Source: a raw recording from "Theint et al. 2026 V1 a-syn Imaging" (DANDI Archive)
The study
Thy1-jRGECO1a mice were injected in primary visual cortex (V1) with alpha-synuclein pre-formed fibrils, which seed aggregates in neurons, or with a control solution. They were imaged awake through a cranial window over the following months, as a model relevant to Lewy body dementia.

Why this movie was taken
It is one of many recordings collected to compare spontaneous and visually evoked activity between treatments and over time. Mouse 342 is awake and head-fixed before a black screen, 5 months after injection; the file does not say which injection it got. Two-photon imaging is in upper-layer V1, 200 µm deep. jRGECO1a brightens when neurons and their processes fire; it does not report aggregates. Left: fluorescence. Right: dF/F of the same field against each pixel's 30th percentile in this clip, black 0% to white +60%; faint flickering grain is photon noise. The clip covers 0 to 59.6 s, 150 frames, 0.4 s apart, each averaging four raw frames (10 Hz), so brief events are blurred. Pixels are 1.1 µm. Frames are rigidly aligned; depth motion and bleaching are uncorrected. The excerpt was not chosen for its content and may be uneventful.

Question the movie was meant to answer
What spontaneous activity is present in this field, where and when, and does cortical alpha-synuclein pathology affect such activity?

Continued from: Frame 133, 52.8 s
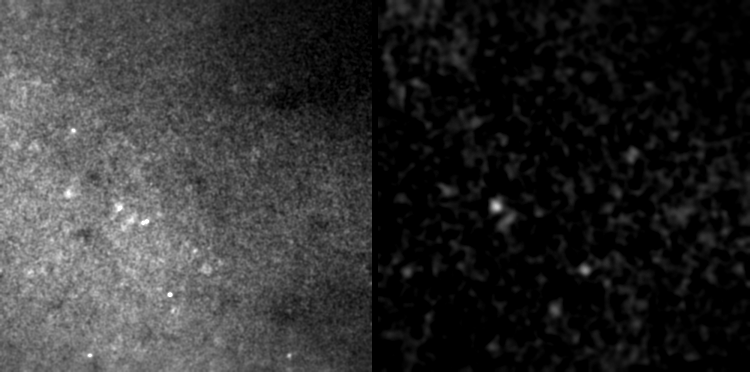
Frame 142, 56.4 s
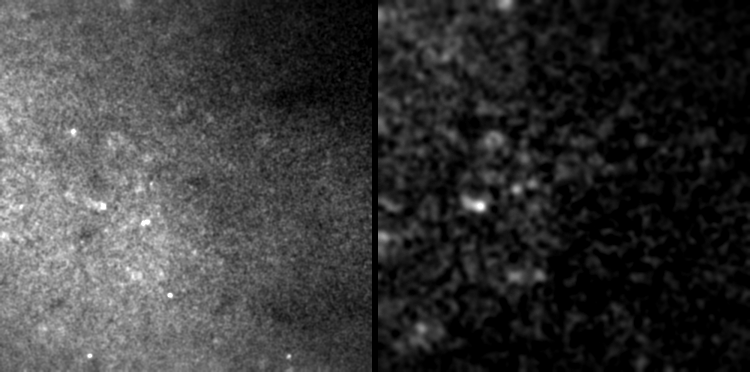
Firing runs through a few separate sites in a quiet network, then a much broader activation recruits one side of the field. By 53.6 s the 52.8 s bout has mostly cleared, although one distant site persists. The adjoining site that flared at 52.4 s is weakly raised again at 54.0 s and strong at 54.4 s, while its former partner stays faint. That re-recruitment supports separate drive. At 54.8 s a site that had also fired at 37.6 and 42.8 s takes over as the strongest, joined by one near the opposite border. It is fading by 55.2 s, when another site is raised, and by 56.0 s activity has moved to one site at the edge and one touching a static punctum.

At 56.4 s neuropil calcium rises abruptly on one side, by 5-8%, while the far corner does not change, and several sites join. One is a ring-shaped profile, probably a soma with sensor excluded from its nucleus; the brightest continues into a short curved process, probably a dendrite. This brightest site had also fired at 19.6, 24.4 and 41.2 s, so it is a regular member of these bouts. Shared recurrent or arousal-related input could drive them. The static puncta hold position, and so one-sided a rise is unlikely to be motion of the whole field.

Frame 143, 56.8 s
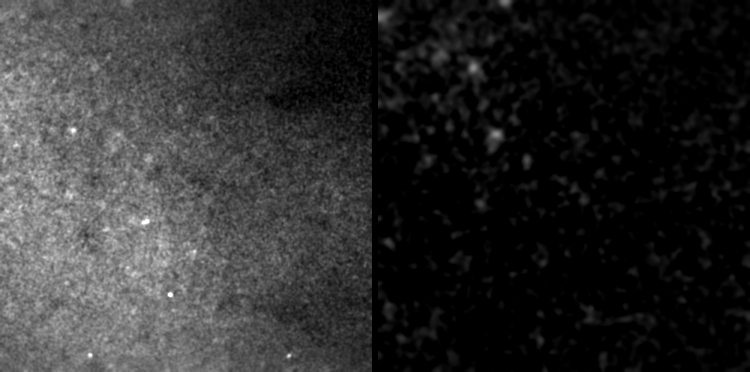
The broad activation collapses within one frame, leaving weak calcium signal in one corner and at a few separate neurons or processes. The ring-shaped soma stays fully raised, though its profile is now an uneven patch, brightest on one side. With a sensor this fast it was probably still spiking. A small site nearer the corner rises as its surroundings fall, and an edge site persists weakly, so sparse activity outlasts the shared drive.

The brightest site and its curved process almost vanish, as do the paired sites near the soma. In Thy1 lines the sensor halves in 0.1-0.2 s (PMC6181368), so a loss of this size in 0.4 s is what an abrupt stop in firing would give. The main puncta hold position and the dark soma-like gaps do not sharpen, and the soma close by keeps its signal. Waning excitation that ends at different times in different cells therefore fits better than a change of focus.

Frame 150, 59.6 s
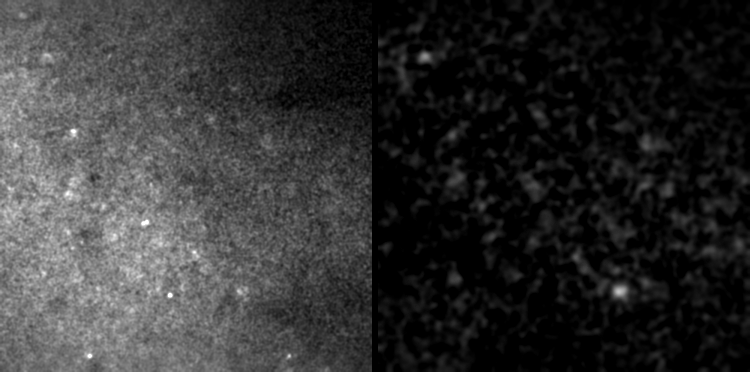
The network ends the clip as it has behaved throughout, with brief firing at separate sites and shared drive now near its lowest. The ring-shaped soma is still raised at 57.2 s and has faded by 57.6 s, as expected once spiking stops, when neuropil calcium is faintly raised in its corner. At 58.0 s one site lights up strongly, with a second well away from it. The first stays almost as bright through 58.8 s, while neuropil falls to 2-4% below its usual low level everywhere and the second fades, so its firing does not track shared drive. By 59.2 s it is near baseline, a fall the sensor can follow if spiking stops. The site is about 13 µm wide, soma-sized and more than twice as wide as a static punctum, so a deposit passing through focus is unlikely.

At 59.6 s a different site flares, one that had been active around 6-9 s, and another rises in the corner, with weak neuropil signal between, probably renewed common input. The activity is sparse and shifting, but without the injection identity or a comparison it cannot show whether synuclein pathology altered it.

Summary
Upper-layer V1 neurons excite one another under local inhibition and arousal-related input. Spiking lets in calcium, which brightens jRGECO1a until the calcium is cleared. Without visual stimulation, small, changing sets of neurons or dendrites fired briefly, with weak, broader neuropil activation every few seconds. The field began near rest (0.0 s). Local bouts followed at 2.4-6.4 s and wider activation at 2.0, 6.4 and 8.8 s. A local cluster fired at 18.0-19.6 s, gave way to a low point at 20.8 s, and three of its members fired together at 21.6 s. One site stayed bright from about 31.6 to 35.6 s and fired again at 37.6 and 39.2 s. The largest neuropil rises, 7-9%, came between 35.6 and 39.2 s, when an edge neuron was also very strong (38.8-39.6 s). A clustered activation at 41.2 s and a four-site event at 42.8 s preceded isolated firing. Neuropil then rose in one corner with few strong sites (51.6 s) and on one side (56.4 s). At 59.6 s two separate sites were active. Static puncta held position and dark gaps kept their contrast through the large neuropil changes, so depth motion is not needed to explain them, though small shifts cannot be excluded.

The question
The movie answers the first part partly and the second not at all. Spontaneous activity was present throughout as sparse firing at scattered sites, sometimes clustered (18.4, 21.6 s) and sometimes isolated (44.0, 58.8 s), with intermittent, weak neuropil rises that could cover the whole field (17.6, 28.8, 35.6 s) or one territory (49.6, 51.6, 56.4 s). Most strong sites are 9-13 µm wide, about the size of cell bodies, and several returned repeatedly; a few could still be dendrites. In other work, seeded fibrils raised spontaneous activity and synchrony of layer 2/3 neurons in somatosensory cortex (PMC8643497). Whether that holds here needs known injections, control mice, more fields and time points, and a measure of aggregates. Nothing here shows aggregates.

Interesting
Local firing and neuropil usually rise together: about four strong sites were active per frame in the highest third of neuropil signal and fewer than two in the lowest. Exceptions go both ways. Single sites stayed bright in low neuropil at 32.0, 44.0 and 58.8 s, whereas the corner rose with almost no strong sites at 51.6 s. Neuropil may carry distant axonal or arousal-related input that makes local spiking likelier without guaranteeing it. Confidence is moderate; pupil and running records plus a separate axonal calcium sensor would test it.

Close neighbours often rise together but fade separately (the trio at 21.6-22.4 s, the pair at 38.8-39.6 s, adjoining sites at 52.4-52.8 s). They may share excitation but differ in inhibition or intrinsic excitability. Confidence is moderate for separate timing, low for the mechanism. Faster volumetric imaging would show whether they are separate cells or branches, and cell-specific stimulation could test their coupling.

The site bright at 31.6-35.6 s far outlasted the others. It is about twice as wide as the static puncta, nearly invisible between bouts, and fired again in this clip; the same place also brightened in another recording of this field at the same age. Confidence that it is a firing neuron or dendrite is therefore fairly high, but why it fires so long is unknown. Recordings from known control mice would show whether such sustained firing is ordinary.

